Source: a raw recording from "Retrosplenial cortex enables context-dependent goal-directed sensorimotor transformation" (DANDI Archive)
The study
Thirsty head-fixed mice learn to lick for water within 1 s of a 3 ms single-whisker deflection, rewarded only in one of two background noises alternating every 20 trials. Licking after a 10 ms tone is always rewarded. The authors ask how context changes cortical activity flow.

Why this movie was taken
One of many sessions imaging task activity; this excerpt was not chosen for what it shows. Awake mouse PB174, left dorsal cortex through cleared skull, widefield jRGECO1a (brighter means more population calcium; line inferred; no single cells). One dF/F panel, -1.8% (black) to +7.7% (white), each pixel's 25th percentile subtracted. Blood volume and movement also alter brightness; no haemodynamic or motion correction here. Anterior right, lateral up, midline bottom; top right is outside the brain. 200 frames, 0.15 s apart (15 raw frames averaged), 0-29.85 s; 27.8 µm pixels, enlarged 2x. Brown noise (whisker rewarded): whisker 2.9 s (lick ~3.3 s, water) and 16.3 s (lick ~16.6 s, water); no-stimulus trial 23.1 s, no lick response. Other movements unlisted. Approximate atlas positions (x,y %): whisker S1 (36,42), S2 (34,26), auditory (26,18); tongue/jaw S1 (61,41), M1 (74,52); anterolateral motor (80,66), whisker M1/M2 (70,81), retrosplenial (43,90).

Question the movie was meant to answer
Does cortical brightness change around whisker deflections, licking and the no-stimulus trial, and where and when?

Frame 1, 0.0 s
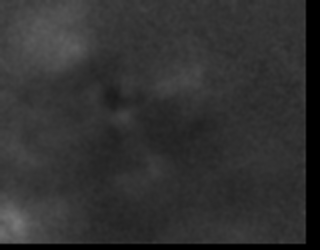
The dorsal cortex of this awake, thirsty mouse links a whisker touch to a decision to lick. In work on similar tasks, a brief deflection travels through brainstem and thalamus to whisker S1, spreads to S2 and whisker motor cortex within tens of milliseconds, and, if the mouse responds, engages tongue and jaw motor areas. jRGECO1a reports the summed calcium of many neurons and their processes, so a brighter region probably holds a more active population, although uncorrected blood volume and movement can mimic this. At 0.15 s per frame, touch-evoked spread will be blurred together, and licking begins only about 0.3-0.4 s after each deflection. The experiment asks how the rewarded noise context shapes this flow; this excerpt offers two rewarded whisker trials and one no-stimulus trial.

Now, 2.9 s before the first deflection, most of the cortex sits close to its low baseline, including whisker S1, the tongue-jaw areas and frontal motor cortex. Modest activity stands out in posterior lateral cortex, around and behind auditory cortex, and at the posterior medial edge, probably visual or retrosplenial cortex. Continuous brown noise might contribute to the first, but spontaneous activity is equally plausible. A small low spot at whisker S1 could be locally quiet cortex or a vessel; one frame cannot tell.

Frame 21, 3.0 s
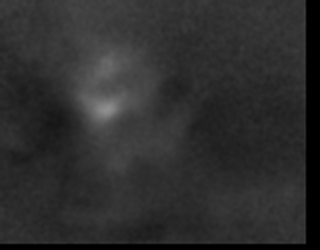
The deflection at 2.9 s has probably just driven the whisker pathway. At 3.0 s, before the reported lick, population calcium peaks in a compact focus at the expected site of whisker S1, with a weaker focus lateral to it near S2. Thalamic input and S1-to-S2 projections could produce this pair, but the averaging hides which area led. Whisker motor cortex shows at most a faint rise, and anterolateral motor cortex stays low, so licking-related frontal activity is not yet evident.

Before the touch, sensory cortex was not silent: brief patches came and went around whisker S1 and more medially, perhaps from self-generated whisking or spontaneous activity. At about 3.2% above baseline, the evoked focus stands out more than any earlier focus at S1, though one trial cannot exclude coincidence. Posterior lateral cortex near auditory cortex brightened around 2.0 s and then faded, so steady noise alone does not explain its activity. A low around S1 widened by 0.4 s and had filled in by 0.8 s, as locally quiet cortex would and a fixed vessel would not.

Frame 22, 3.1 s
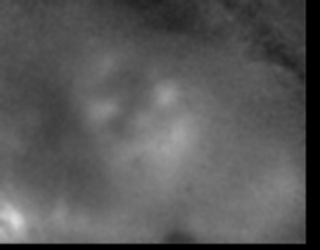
Between touch and the reported lick at about 3.3 s, the response changes from a local sensory event into activity across much of dorsal cortex. Whisker S1 and the site near S2 keep about the same brightness but no longer dominate, as expected when a brief deflection's drive fades while the surroundings brighten by some 2%. The strongest central rise is anterior and medial to whisker S1: a compact new spot lies between it and tongue-jaw S1, and a broader patch fills probable limb sensorimotor cortex. Whisker motor and anterolateral motor cortex, low one frame earlier, also rise more diffusely.

Recruitment this close to the lick fits movement preparation or onset, with jaw, whisker and posture signals mixed in; one trial cannot separate these from the decision. The very bright posterior medial corner may include visual or retrosplenial activity, but its sharp structure, with dark patches along the brain's edges, suggests that head or brain movement contributes.

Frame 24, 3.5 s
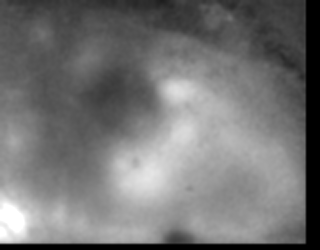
Licking has begun by report (about 3.3 s), and activity now dominates in body and orofacial sensorimotor cortex rather than in the touched-whisker pathway. The limb band seen emerging at 3.1 s strengthens first, then its peak moves medially and posteriorly, into probable hindlimb and trunk cortex, while the forelimb part stays high. The compact orofacial focus brightens and spreads anteriorly toward tongue-jaw S1, and a broad rise follows along lateral frontal cortex through tongue-jaw M1 to anterolateral motor cortex. Tongue, jaw and water feedback, motor commands and a postural adjustment could all contribute; because the limb rise preceded the reported lick, water cannot have started it.

Whisker S1 goes the other way: its focus disappears, and its brightness falls from about 2.4% to 1.0% while its neighbours rise to 5-6%. That is a return toward its pre-touch level rather than a drop below it, so the end of a brief touch response with calcium decay is enough to explain it. Recurrent inhibition or movement-related suppression could be hidden under scattered light, but is not shown. Whisker motor cortex rises only moderately. The posterior medial corner keeps brightening, which movement could still exaggerate.

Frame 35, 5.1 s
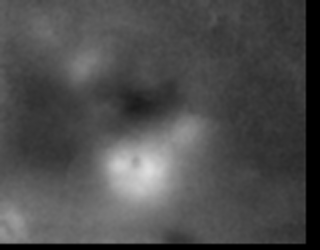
Cortical activity narrows over the 1.6 s after the first licks: the frontal and orofacial response subsides while limb and trunk sensorimotor cortex stays active. Lateral frontal cortex, including tongue-jaw M1 and anterolateral motor cortex, dims early and is near baseline by 5.1 s. The orofacial focus fades more gradually and is lost by 4.8 s. Licking may be waning or becoming less dependent on this drive, but later licks are not reported. The probable hindlimb-trunk region instead peaks around 4.1-4.2 s and remains brightest, with a weaker forelimb extension, which suggests continued body movement or posture feedback.

Whisker S1 does not stay low. It reaches its pre-touch level by 3.9 s, then a focus reappears at the touch-evoked site from 4.3 to 5.0 s, at about 2.5%, not far below the evoked 3.2%. The low meanwhile narrows to cortex just anterior to S1 and drops below its pre-touch level only around 5.1 s. A focus between auditory cortex and S2 strengthens from about 4.1 s, then weakens. Self-generated whisker touch could drive both foci, since no second deflection is listed. The posterior medial corner falls and rebounds repeatedly, so movement remains a concern there.

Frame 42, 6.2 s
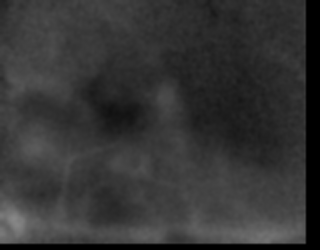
Activity in the limb and trunk cortex makes one last shift and then switches off. From 5.1 to 5.4 s the peak moves forward and laterally, from probable hindlimb-trunk toward forelimb cortex, reversing the earlier drift. A change in posture or a paw movement could do this, but body movement was not reported. The whole band then falls steeply by 5.7 s and is near baseline by 6.0 s. The forelimb signal halves in about 0.2 s, faster than the 0.39 s half-decay measured for jRGECO1a in mouse visual cortex (PMC4846379), so firing probably stopped abruptly and a blood-volume or motion change probably added to the fall. The focus between auditory cortex and S2 fades with it, so a movement bout or shared state may have ended.

Whisker S1 and nearby cortex lighten slightly at 5.4 s, then darken again as limb activity collapses, now below their pre-touch level. Suppression by ongoing limb movement therefore fits poorly; delayed blood-volume increase or a lasting quiet state is plausible. Lateral frontal cortex also ends low. The posterior medial corner brightens with the limb band but outlasts it, while fine vessel-like lines emerge behind it, so blood and movement effects remain possible.

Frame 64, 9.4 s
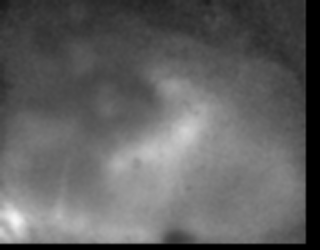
Without a listed stimulus, the cortex passes through a quiet, patchy state and then switches into a broad active one. From 6.3 s a low covers S1, orofacial and lateral frontal cortex; by 6.8 s it is deepest between whisker S1 and tongue-jaw S1, while the medial strip, including probable retrosplenial cortex, brightens. By 7.2 s the low shrinks toward tongue-jaw S1, and it is gone by 7.8 s. This quick, moving low fits a passing local quiet state better than the slow blood-volume increase I considered earlier, though blood may contribute. Medial activity spreads into trunk-hindlimb cortex, then fades by 8.4 s. Transient foci in probable visual cortex, near auditory cortex and around S1 look spontaneous or self-generated.

Between 9.3 and 9.4 s, within a single frame, a limb sensorimotor band, strongest in probable forelimb cortex, brightens with an orofacial focus and much of frontal cortex. Whisker S1 shows only a faint focus. The resemblance to 3.5 s suggests that self-initiated movement or arousal can recruit this network without a whisker deflection, but movement was not reported. The brighter posterior medial corner again allows some motion contribution.

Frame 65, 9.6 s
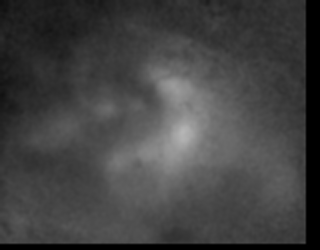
Limb and orofacial sensorimotor cortex remains active as the broader brightening around it collapses within one 0.15 s frame. The forelimb peak dims only moderately and the orofacial focus barely changes, while the hindlimb-trunk end of the band, medial cortex and much of frontal cortex fall more. The two foci therefore probably reflect sustained local drive or lingering calcium, perhaps from paw and face movement, though none was reported.

The posterior medial corner and the fine vessel-like line nearby vanish together. Such a large, sharply structured loss is too abrupt for jRGECO1a decay or blood volume alone, so a brief head or brain shift probably ended. My 9.4 s reading of broad frontal and medial recruitment was thus probably too strong, since movement may have added to it.

The faint whisker S1 focus becomes slightly clearer, and a weak patch behind it, probably in visual or parietal association cortex, stands out mainly because its surroundings darken. With no deflection listed, self-generated whisker touch is possible, but unproven.

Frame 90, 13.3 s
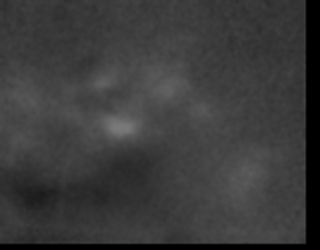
With no listed stimulus, the cortex runs through spontaneous or self-generated episodes, one of which resembles a whole touch-and-lick response. The limb and orofacial activity has mostly faded by 10.2 s, but at 10.8 s the forelimb-to-hindlimb band returns with medial cortex, whisker S1 and a patch near S2 and auditory cortex. No distinct orofacial focus returns with it, so the two can be recruited separately, perhaps by paw or postural movement without much face movement. This bout is near baseline by 12.2 s.

At 12.3 s a strong focus appears at the anterior-lateral edge of whisker S1, with S2, limb and medial frontal cortex. By 12.5-12.6 s the S1 focus fades while an orofacial focus and lateral frontal cortex, through tongue-jaw M1 to anterolateral motor cortex, become dominant and outlast the limb band. Self-generated whisker and jaw movement is likely, although neither was reported.

A deep low then covers whisker S1 and cortex just anterior to it from 12.8 to 13.2 s. By 13.3 s it is gone, and a compact focus sits near the medial edge of whisker S1, while hindlimb-trunk cortex darkens. A low here without a recent deflection shows that externally evoked touch is not required; quieting after a strong local burst would suffice.

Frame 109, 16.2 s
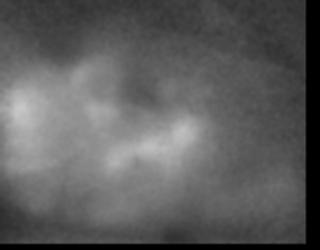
The cortex moves through a quiet state and then enters a broad active one around the second deflection. Activity near whisker S1 extends anteriorly by 13.8 s, with probable visual cortex, then gives way to a limb-trunk band by 14.4 s. By 14.7 s most areas are low, deepest near probable retrosplenial cortex, while small foci persist around whisker S1. That low lifts by 15.0 s, but others take its place in visual and posterior medial cortex through 15.3 s, which fits a quiet state passing between areas, though midline blood or motion could add.

From 15.6 s whisker S1, frontal and orofacial cortex climb slowly, and S1 is already above 2% at 16.1 s. Then, in the single frame at 16.2 s, visual cortex and the hindlimb-to-forelimb band brighten strongly, while the cortex between S1 and tongue-jaw S1 stays relatively low and frontal cortex rises modestly. The deflection is listed at 16.3 s, so early touch input might overlap this averaged frame, but the pattern lacks the focal S1 peak of 3.0 s. Arousal or self-initiated movement is likelier. The touch therefore probably arrives in a more active cortex than on the first trial, which complicates attributing later activity to it.

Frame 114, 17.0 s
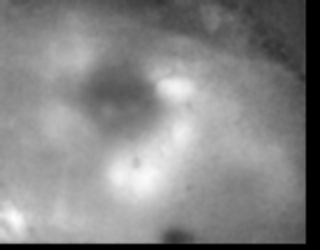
Licking again engages an orofacial, limb and lateral frontal network, although the touch itself leaves a weaker trace than on the first trial. By 16.4 s, just after the deflection, a pre-existing patch at whisker S1 sharpens modestly, while a much clearer orofacial focus appears beside tongue-jaw S1. Because this precedes the reported lick at 16.6 s, it fits preparatory or early face movement rather than water feedback. Visual cortex briefly peaks, and the pre-touch limb band fades.

By 16.6 s nearly everything dims and the orofacial focus almost vanishes, then returns by 16.8 s; such a brief, widespread dip suggests some movement artefact. After the lick, the orofacial focus, limb-trunk band and lateral frontal cortex, including tongue-jaw M1, climb together through 17.0 s.

The low anterior to whisker S1, present before touch, spreads over S1 as on the first trial. It is low only beside its bright neighbours: S1 falls from about 3.8% to 1.1% at 16.6 s and is back near 2% at 17.0 s, still above baseline. A fading touch response and pre-touch activity could explain this, and suppression is not needed. The sharply structured posterior medial brightening again suggests head or brain motion.

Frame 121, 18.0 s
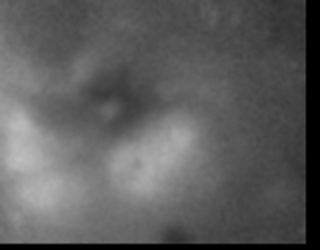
The lick-related network separates again: orofacial activity ends first, while limb-trunk cortex continues and then surges with probable visual cortex. The orofacial focus peaks at 17.1 s and is nearly lost by 17.7 s, as lateral frontal cortex dims. This repeats the order after the first lick and fits waning tongue and jaw drive with continuing body movement, though neither was reported.

By 17.7 s, both visual cortex and the limb band exceed the display range. No visual stimulus is listed; arousal or body movement is a likely cause, since in other mice running first depolarises visual cortex and keeps limb cortex depolarised (PMC5883328). The posterior medial corner regains its 17.0 s brightness, so motion may inflate the surge, although the smooth shape of the visual and limb peaks argues for activity beneath it. Both fall steeply by 18.0 s, with limb activity shifting toward forelimb at 17.9 s and visual activity retreating posteriorly and medially; the limb signal nearly halves in one frame, too fast for indicator decay alone, so movement or blood probably adds to the dimming.

Whisker S1 remains darker than its surroundings through the surge, but rises with them to about 3%, and a small focus inside it persists, so S1 is not silenced.

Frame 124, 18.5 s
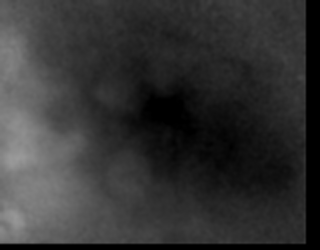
The cortex leaves its post-lick active state and enters a regional low, while visual cortex stays comparatively active. The limb band switches off first: its forelimb end drops by 18.1 s, the hindlimb-trunk end outlasts it, and by 18.3 s only a faint patch remains, consistent with waning paw or body movement, though none was reported. As the band goes, a compact focus appears at the anterior-lateral edge of whisker S1, separate from the earlier one; self-generated whisker input might drive it, but it nearly vanishes by 18.5 s.

In that last step a deep low opens between whisker S1 and tongue-jaw S1 and reaches across forelimb cortex into tongue-jaw M1 and anterolateral motor cortex. It resembles the low at 6.8 s, also following limb-band collapse, so a local quiet state fits better than suppression by ongoing movement. Such an abrupt fall, as a dark midline spot disappears, leaves room for motion or blood effects. Visual activity dims only gradually, so this is not a uniform loss.

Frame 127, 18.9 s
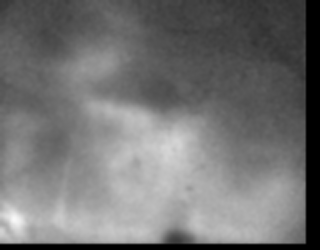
The cortex leaves its quiet state abruptly for a new active bout, with no listed stimulus. At 18.6 s the low first spreads posteriorly and medially, past whisker S1 and around hindlimb-trunk cortex, while visual cortex stays active with a sharper border. By 18.8 s the low is lifting, visual cortex has dimmed, and paired foci appear along whisker S1 and near S2. Both strengthen by 18.9 s as forelimb, hindlimb-trunk and medial cortex brighten steeply, and whisker motor cortex climbs with them to about 4.5%.

The S1-S2 pair resembles the touch response at 3.0 s, but self-generated whisking or whisker contact is the likely source here, fitting the whisker motor rise, with body movement recruiting limb cortex. Lateral frontal cortex also climbs by 2.5-3% in this last frame, reaching a moderate level, but no distinct orofacial focus forms, so this differs from the lick-related pattern.

The dark midline spot and vessel-like line return at 18.8 s, before the main surge. Head or brain motion probably inflates the broad medial and frontal rise, but explains the separate S1 and S2 foci less well.

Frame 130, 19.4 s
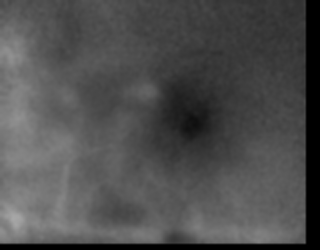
The bout breaks up within half a second, and forelimb and orofacial cortex fall into a deep low while posterior cortex stays active. The S1 focus weakens first, by 19.1 s, with the S2 focus outlasting it slightly. This fits a brief whisker input or self-generated whisking, though neither was reported. Hindlimb-trunk cortex stays bright through 19.1 s, then collapses by 19.4 s.

A low beside tongue-jaw S1 at 19.2 s deepens and shifts medially and anteriorly toward probable forelimb cortex. As at 6.8 and 18.5 s, it follows limb-band collapse, so a local quiet state after strong activity, perhaps through recurrent inhibition, looks more plausible; so rapid a shift fits blood volume alone poorly. A small focus returns at the anterior-lateral edge of S1, near the 18.3 s site, and a second low opens near retrosplenial cortex.

Visual cortex and the posterior lateral edge brighten until 19.2 s and have dimmed only a little by 19.4 s, so posterior activity outlasts the rest for a moment. The posterior medial corner drops abruptly at 19.1 s, supporting a motion contribution to the 18.9 s medial rise.

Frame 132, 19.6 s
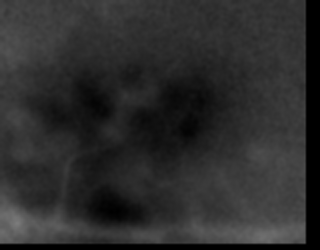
The quiet state that began in forelimb cortex now reaches whisker S1, then retrosplenial and visual cortex, so it arrives in stages from front to back. By 19.5 s a second low opens over whisker S1 and curves around its small anterior-lateral focus, which nearly disappears, while visual cortex dims only partly. By 19.6 s visual and posterior lateral cortex lose most of their activity, patches of low extend behind S1, and the retrosplenial low deepens sharply. Anterolateral and whisker motor cortex settle near baseline without joining the lows. Separate lows with faintly brighter gaps between them suggest that local populations fall quiet in turn, probably through reduced shared arousal drive or recurrent inhibition.

The steep posterior loss may exceed indicator decay alone. Delayed blood-volume increase could add to it, and the fading dark midline spot, as at 18.5 s, allows some motion, although the vessel-like line stays in place.

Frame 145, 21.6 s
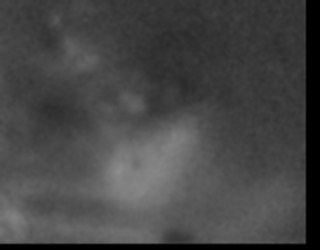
The quiet state reaches its deepest point in probable visual cortex, then activity returns region by region. At 20.0 s visual cortex falls below the display floor; it lifts partly for one frame at 20.1 s, then is below the floor again from 20.3 s and clears by 20.7 s. Meanwhile the retrosplenial low lifts and whisker motor cortex brightens. In other mice, arousal depolarises and then hyperpolarises visual cortex (PMC5883328), so a silent phase after its earlier activity is plausible. The fast flicker is too quick for blood volume alone, which may still deepen the low. The vessel-like line stays in place, so motion explains it poorly.

Foci around whisker S1 and toward tongue-jaw S1 appear at 20.3 s, shift among neighbouring sites through 21.0 s, then weaken. With no listed stimulus, self-generated whisker and face movements could drive them. Visual cortex rebounds above its surroundings by 21.0 s.

Limb-trunk cortex stays low until 21.3 s, then brightens moderately by 21.6 s, to less than half its lick-related level, as visual activity fades, perhaps from paw or body movement. Orofacial and lateral frontal cortex do not join, so limb recruitment is again separable.

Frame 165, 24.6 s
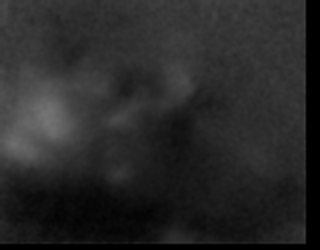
On the no-stimulus trial, the cortex recruits much of the lick-associated network without a whisker deflection or a reported lick response. Limb activity has collapsed by 22.1 s as visual cortex brightens, then partly returns at 22.6 s. At 23.1 s a strong focus appears at or just behind auditory cortex and is largely gone by 23.4 s; no tone is listed, so self-generated sound or spontaneous activity could drive it.

The wider network starts to rise at 23.3 s and peaks at 23.4 s, about 0.3 s after the trial mark: an intense focus beside tongue-jaw S1 joins a bright hindlimb-to-forelimb band and lateral frontal cortex through tongue-jaw M1 to anterolateral motor cortex, while whisker S1 shows only a faint focus. Face, jaw or postural movement without a counted lick is plausible, so this pattern alone cannot report the decision to lick. The posterior medial corner flashes at the peak only, so motion may add to that frame, but the focus and band continue at 23.6 s without it.

The network fades by 24.1 s, with frontal cortex first; visual cortex brightens as it goes, and by 24.6 s a deep low covers retrosplenial cortex and reaches forelimb cortex. Local quieting fits, but the midline spot turning from dark to faintly bright leaves room for motion or blood effects.

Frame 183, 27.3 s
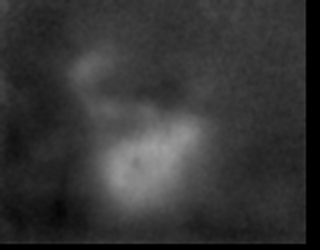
Limb and trunk cortex switches abruptly from quiet to strongly active, with no listed stimulus, after an interval dominated by visual cortex. At 25.1 s, activity in probable visual cortex accompanies a modest rise in retrosplenial, orofacial and frontal cortex. By 25.5 s it has spread along the posterior lateral edge while lows open around whisker S1 and medially. Nearly all areas are quiet by 25.9 s, and visual cortex recovers only partly at 26.4 s.

Between 26.9 and 27.3 s, a band from hindlimb-trunk to forelimb cortex brightens steeply, as visual activity fades. A separate focus appears between auditory cortex and S2, with a weak bridge through whisker S1. This pairing recalls 5.1 and 10.8 s, so paw or postural movement with self-generated touch or sound is plausible, though unreported. Orofacial and lateral frontal cortex again stay low, unlike around licking. The posterior medial corner stays dark, so motion is a poorer explanation than in earlier bouts.

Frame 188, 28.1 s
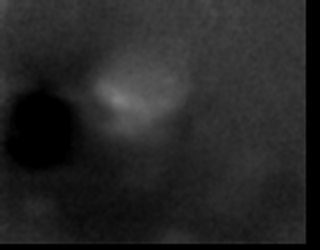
The cortex splits into opposite states: limb and trunk activity shuts off, whisker S1 becomes active, and probable visual cortex falls silent. The limb band fades by 27.6 s with the focus between auditory cortex and S2, so the bout ends as abruptly as earlier ones. A low near retrosplenial cortex appears then and weakens by 27.9 s, while activity rises briefly in visual and posterior lateral cortex.

From 27.9 s a low opens within that active visual territory, and by 28.1 s it has swallowed the neighbouring patch and dropped below the display floor. This repeats the 20.0 s sequence, so a local silent phase after activity, perhaps through recurrent inhibition, is likely; blood volume alone would be slow for this, though it may deepen the low.

A small focus anterior to whisker S1 meanwhile grows into a broad patch, peaking at S1 itself by 28.1 s. No deflection is listed, so self-generated whisking or contact is plausible. Lateral frontal cortex stays low, so this S1 activity does not recruit the lick-associated network.

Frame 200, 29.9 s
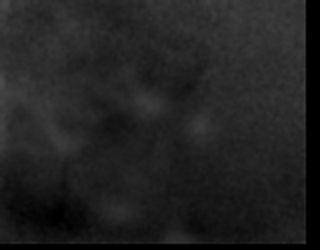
The unprompted S1 episode peaks and ends while visual cortex leaves its deepest silence only partly, and short-lived local activity follows. The S1 focus is brightest at 28.2 s, as distinct from its surroundings as the touch response at 3.0 s, then fades into a weak ring by 28.4 s and is lost by 28.7 s. The visual low shifts slightly anteriorly while still below the display floor and rises above it by 28.7 s, but visual cortex stays below baseline and sinks again at 29.3-29.4 s, returning to baseline only at 29.7 s. So slow a recovery leaves more room for a blood-volume contribution than the abrupt onset did.

At 28.9 s a focus just behind auditory cortex accompanies a diffuse limb-medial rise, which tightens around hindlimb-trunk cortex by 29.3 s, with a spot near tongue-jaw S1. At 29.4 s a wide low opens over retrosplenial and posterior medial cortex. By 29.6 s two foci, in and anterior to whisker S1, stand out; both dim by 29.9 s. Self-generated touch, movement or sound could contribute.

Across the excerpt, orofacial and lateral frontal recruitment accompanies both licks, but also the no-lick trial and bouts at 9.4 and 12.5 s with no listed event. With spontaneous S1 foci this strong, even the 3.0 s touch response remains suggestive, and two rewarded trials cannot test context.

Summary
In this task, whisker touch is thought to pass from thalamus to whisker S1, then S2 and motor cortex, while licking engages tongue, jaw and frontal areas. In a related task, focal S1 and S2 responses came first, then widespread activity that largely followed movement (PMC8285666). jRGECO1a sums the calcium of many neurons. After the first deflection, S1 and a site near S2 brightened (3.0 s). By 3.5 s, around licking, limb, orofacial and lateral frontal cortex dominated and S1 was back toward its pre-touch level. The second deflection met an already active cortex (16.2 s) and left a weaker S1 trace (16.4 s), but a similar network followed (17.0 s). Both times, orofacial and frontal activity faded before limb-trunk activity (4.8-5.1 and 17.7-18.0 s).

Between trials, limb-trunk cortex switched on and off repeatedly (10.8, 21.6, 27.3 s), S1 showed foci without a listed touch (4.4, 12.3, 18.9, 28.2 s), and much of the lick-associated network appeared without a listed event (9.4, 12.5 s). Lows opened within a fraction of a second; some cleared within about a second (6.8, 20.0 s), others lingered (28.1 s). Movement and arousal are likely drivers, but neither was recorded here.

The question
Partly answered. Cortical brightness clearly changes around both whisker-lick trials: S1 and near S2 at 3.0 s, then limb, orofacial and lateral frontal cortex at 3.1-3.5 s; a modest S1 sharpening and an orofacial focus at 16.4 s, then the wider network at 16.8-17.1 s. The no-stimulus trial was not silent: auditory-adjacent cortex brightened at 23.1 s and much of the lick-associated network peaked at 23.4 s, without a reported lick response. Brightness therefore does not isolate touch or decision. Similar spontaneous bouts, possible motion and blood effects, 0.15 s averaging and only three trials prevent firm attribution; several falls were faster than jRGECO1a decay (PMC4846379), so calcium alone does not explain them. Context cannot be tested, because both deflections were rewarded.

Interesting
1. Limb-trunk cortex activates without a distinct orofacial focus (10.8, 21.6, 27.3 s) and outlasts it after licks, whereas at 12.6 s the orofacial focus outlasts the limb band. Separate body and face movements may drive each. The dissociation is fairly secure, its cause unproven. Video of paws, jaw and whiskers, regressed against activity, would test it.

2. Whisker S1 is darker than its surroundings around licking (3.5, 17.0 s), but not below its pre-touch brightness. The simplest reading is a touch response ending while neighbours rise. A similar relative low accompanied a tone-cued lick in another mouse of this dataset, so touch is not required, and arousal hyperpolarises barrel cortex in other work (PMC5883328). Low confidence in true suppression here. Haemodynamic correction, catch-trial licks and S1 recordings from inhibitory and excitatory cells would separate these.

3. Deep lows often follow strong activity and sometimes shift, notably in visual cortex (20.0, 28.1 s). Local silent phases through recurrent inhibition or falling arousal are possible; arousal depolarises and then hyperpolarises visual cortex in other mice (PMC5883328). The lows are clear, the mechanism uncertain, and the slow recovery after 28.1 s could include blood. Electrode recordings with pupil tracking and haemodynamic imaging would show whether firing stops; a calcium-insensitive fluorophore in licking mice would control for motion and blood.

